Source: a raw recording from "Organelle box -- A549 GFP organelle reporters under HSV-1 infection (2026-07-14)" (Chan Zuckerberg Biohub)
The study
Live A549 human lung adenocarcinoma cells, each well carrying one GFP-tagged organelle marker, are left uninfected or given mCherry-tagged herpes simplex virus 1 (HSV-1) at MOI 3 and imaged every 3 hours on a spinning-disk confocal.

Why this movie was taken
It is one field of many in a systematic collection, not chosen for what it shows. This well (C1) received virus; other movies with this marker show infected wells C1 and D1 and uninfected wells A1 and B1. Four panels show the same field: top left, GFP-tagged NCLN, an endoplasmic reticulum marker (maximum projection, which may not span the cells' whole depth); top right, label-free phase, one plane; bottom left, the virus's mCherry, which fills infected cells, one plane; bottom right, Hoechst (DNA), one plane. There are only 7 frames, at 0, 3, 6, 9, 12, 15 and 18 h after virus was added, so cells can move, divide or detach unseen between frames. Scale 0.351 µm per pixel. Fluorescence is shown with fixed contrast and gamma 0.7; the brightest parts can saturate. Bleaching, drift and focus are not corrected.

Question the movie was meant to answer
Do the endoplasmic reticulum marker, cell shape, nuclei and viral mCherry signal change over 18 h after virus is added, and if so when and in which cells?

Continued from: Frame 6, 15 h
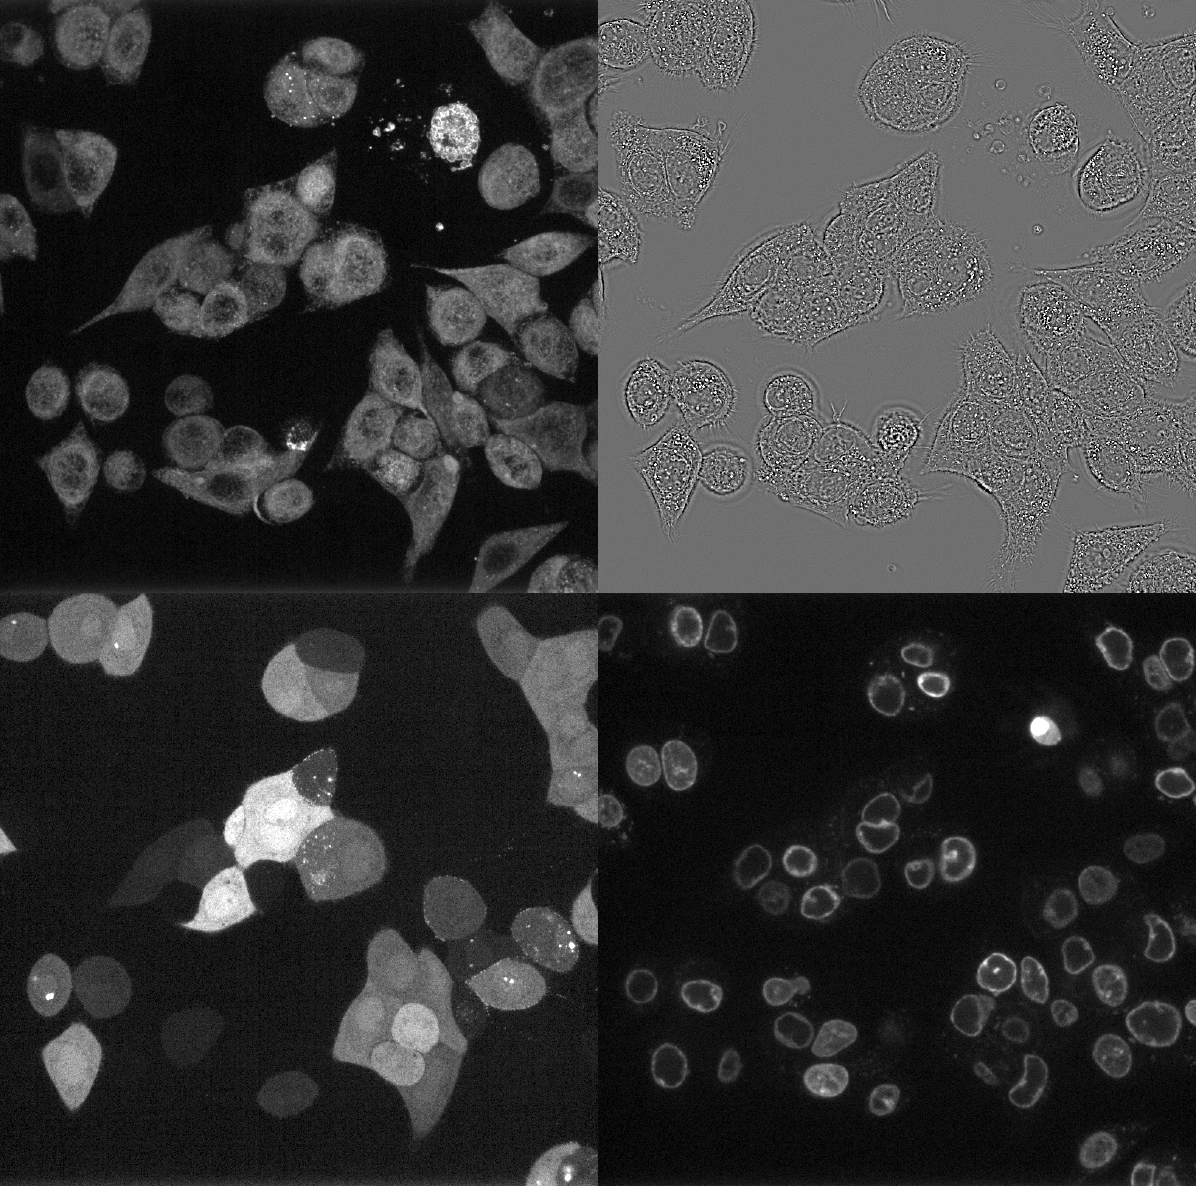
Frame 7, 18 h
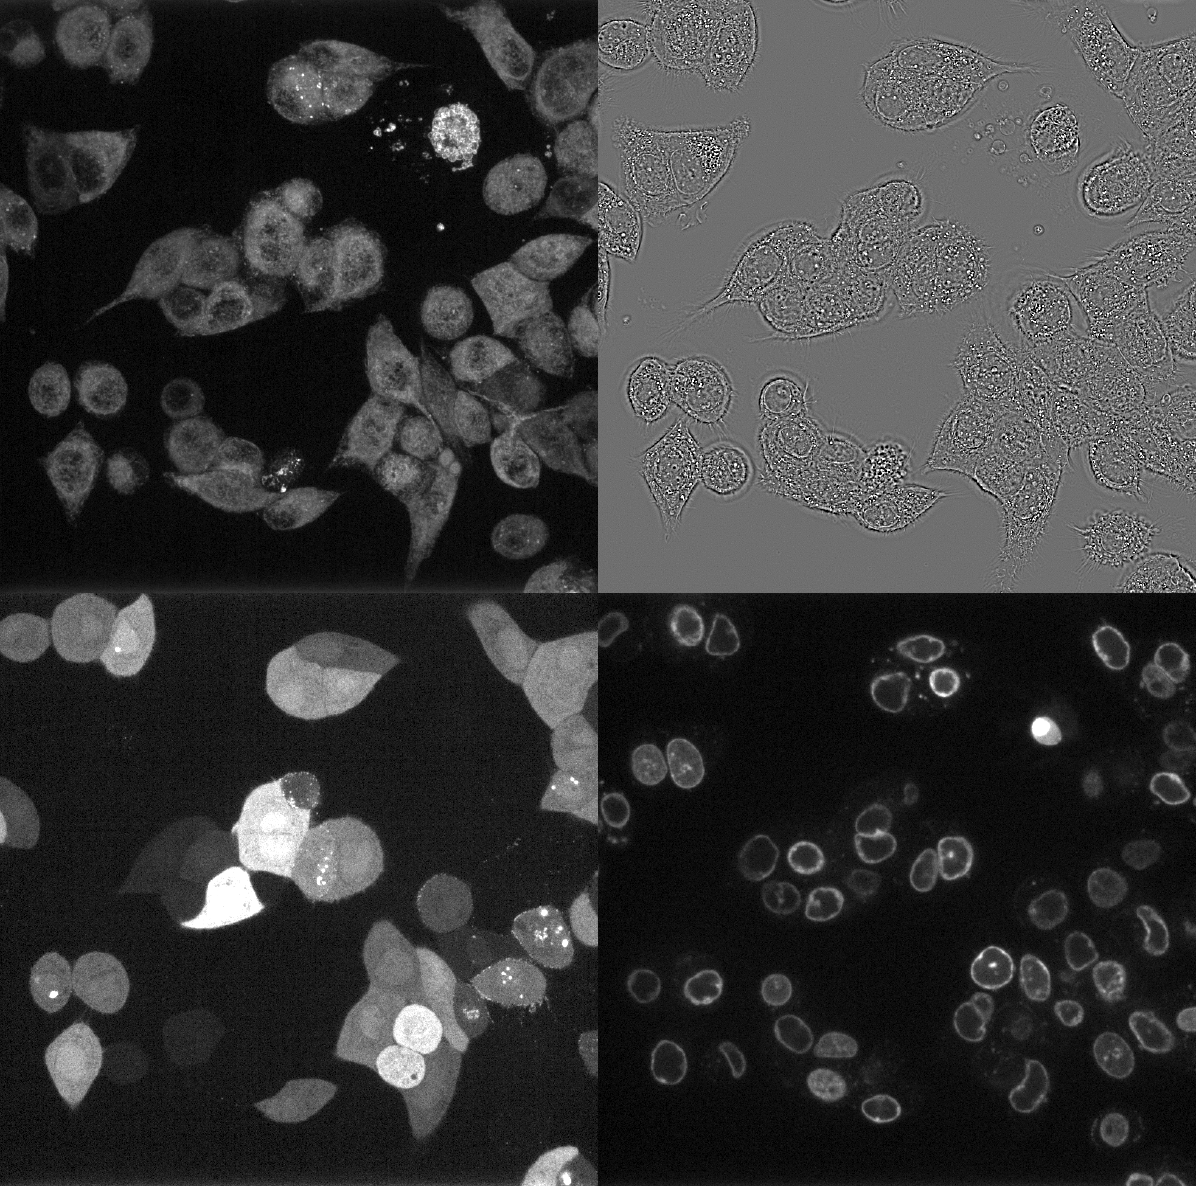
Viral expression is still climbing at 18 h, but unevenly. The late-starting cell just below the central producer now outshines it, reaching display saturation. The two round island cells have brightened sharply, as has the island's right-hand outer cell, which now stands out from its neighbours across a clear border. A dim cell of the lower-left group has caught up with its partner, and its round neighbour is newly faintly positive. The left-hand pair and a few lower-cluster cells remain negative with textured nuclei, so some cells have escaped productive infection or lag far behind.

Of the two cells beside the central producer, puncta fill only the one touching it, and they have enlarged and gathered inward. That fits uptake and endosomal merging, though viral assemblies remain possible. A small cell beside the island has also gained a compact mCherry-bright cluster.

Cell shape is still dynamic. The compact upper group has re-extended a tapered process, while a cell at the lower right without clear mCherry, spread at 15 h, has rounded onto spiky retraction fibres. The vacuolated body in the lower cluster has little diffuse NCLN, leaving scattered clumps; elsewhere the ER marker still largely fills the cytoplasm.

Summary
HSV-1 uses the host nucleus to express and replicate its genome and, from other work, the ER to make its glycoproteins. Here, mCherry reports viral gene expression and NCLN shows the ER. At 0 h the A549 cells were mostly spread and mCherry-negative. By 3 h some had retracted, still without the reporter, and a strongly NCLN-positive cell was dead by 6 h.

At 6 h a few cells became faintly mCherry-positive and several nuclei lost interior Hoechst texture, leaving chromatin at the rim. Growing viral replication compartments probably caused this. Expression rose steeply by 9 h, reached about two thirds of the cell area by 12 h and kept climbing to 18 h. Rimmed nuclei became common, although the left-hand pair and a few other cells stayed negative and textured.

The sheet shrank from about 68% to 36% of the field as cells rounded or tapered, but some positive cells stayed spread and some negative ones rounded. The ER kept filling the cytoplasm of most cells, so infection advanced without obvious ER collapse.

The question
The movie answers this largely when set beside uninfected wells. mCherry and nuclei give the clearest answer: both change in a few cells at 6 h and in most by 15–18 h. Three uninfected fields stay mCherry-negative with textured nuclei. At 6 h a rimmed nucleus lies in a lower-left cell whose mCherry becomes detectable only at 9 h, so remodelling can precede the reporter.

Shape changes from 3 h onward, though not only in positive cells. Two other infected fields also lose cover, whereas the three uninfected fields spread to 84–93% cover and show dividing cells late in the run, so the retraction goes with virus exposure. No clear mitotic figure appears in this field.

NCLN distribution follows cell shape; the bright clumps in the lower cluster belong to a dying cell or remnant probably present since 0 h. Median NCLN falls to about 45% of its starting level here and to about 68–78% in the uninfected fields. Bleaching or general decline therefore explains part of it. The negative pair dims at least as much as the rest, so the extra loss does not track the reporter. Three-hour gaps hide exact onsets.

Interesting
1. Late starters can overtake early ones. A cell just below the brightest central producer lacked clear mCherry at 9 h, nearly matched that producer at 15 h and outshone it at 18 h. Expression rate may depend on cell state or genome number as well as onset; in other HSV-1 work both the timing and rate of viral expression vary between single cells (PMC6570482). I am fairly sure of the ranking, less of the cause, because cell thickness and focus contribute. Frequent z-stacks with genome counting would test this.

2. mCherry puncta enlarged in a cell touching the central producer between 15 and 18 h. They could be internalised neighbour material or viral assemblies. The puncta are clear, but their origin is uncertain. Endosome labelling, and mixing mCherry-virus producers with cells infected by a differently coloured virus, would separate these.

3. The negative left-hand pair kept broad attachment and textured nuclei through 18 h. They may have received no genomes, or silenced them; in fibroblasts, most virus-exposed cells without reporter still held low viral transcripts, which was read as abortive infection (PMC6570482). I am confident they lack detectable expression, but not that they are uninfected. Viral DNA FISH with immediate-early protein staining would distinguish these.

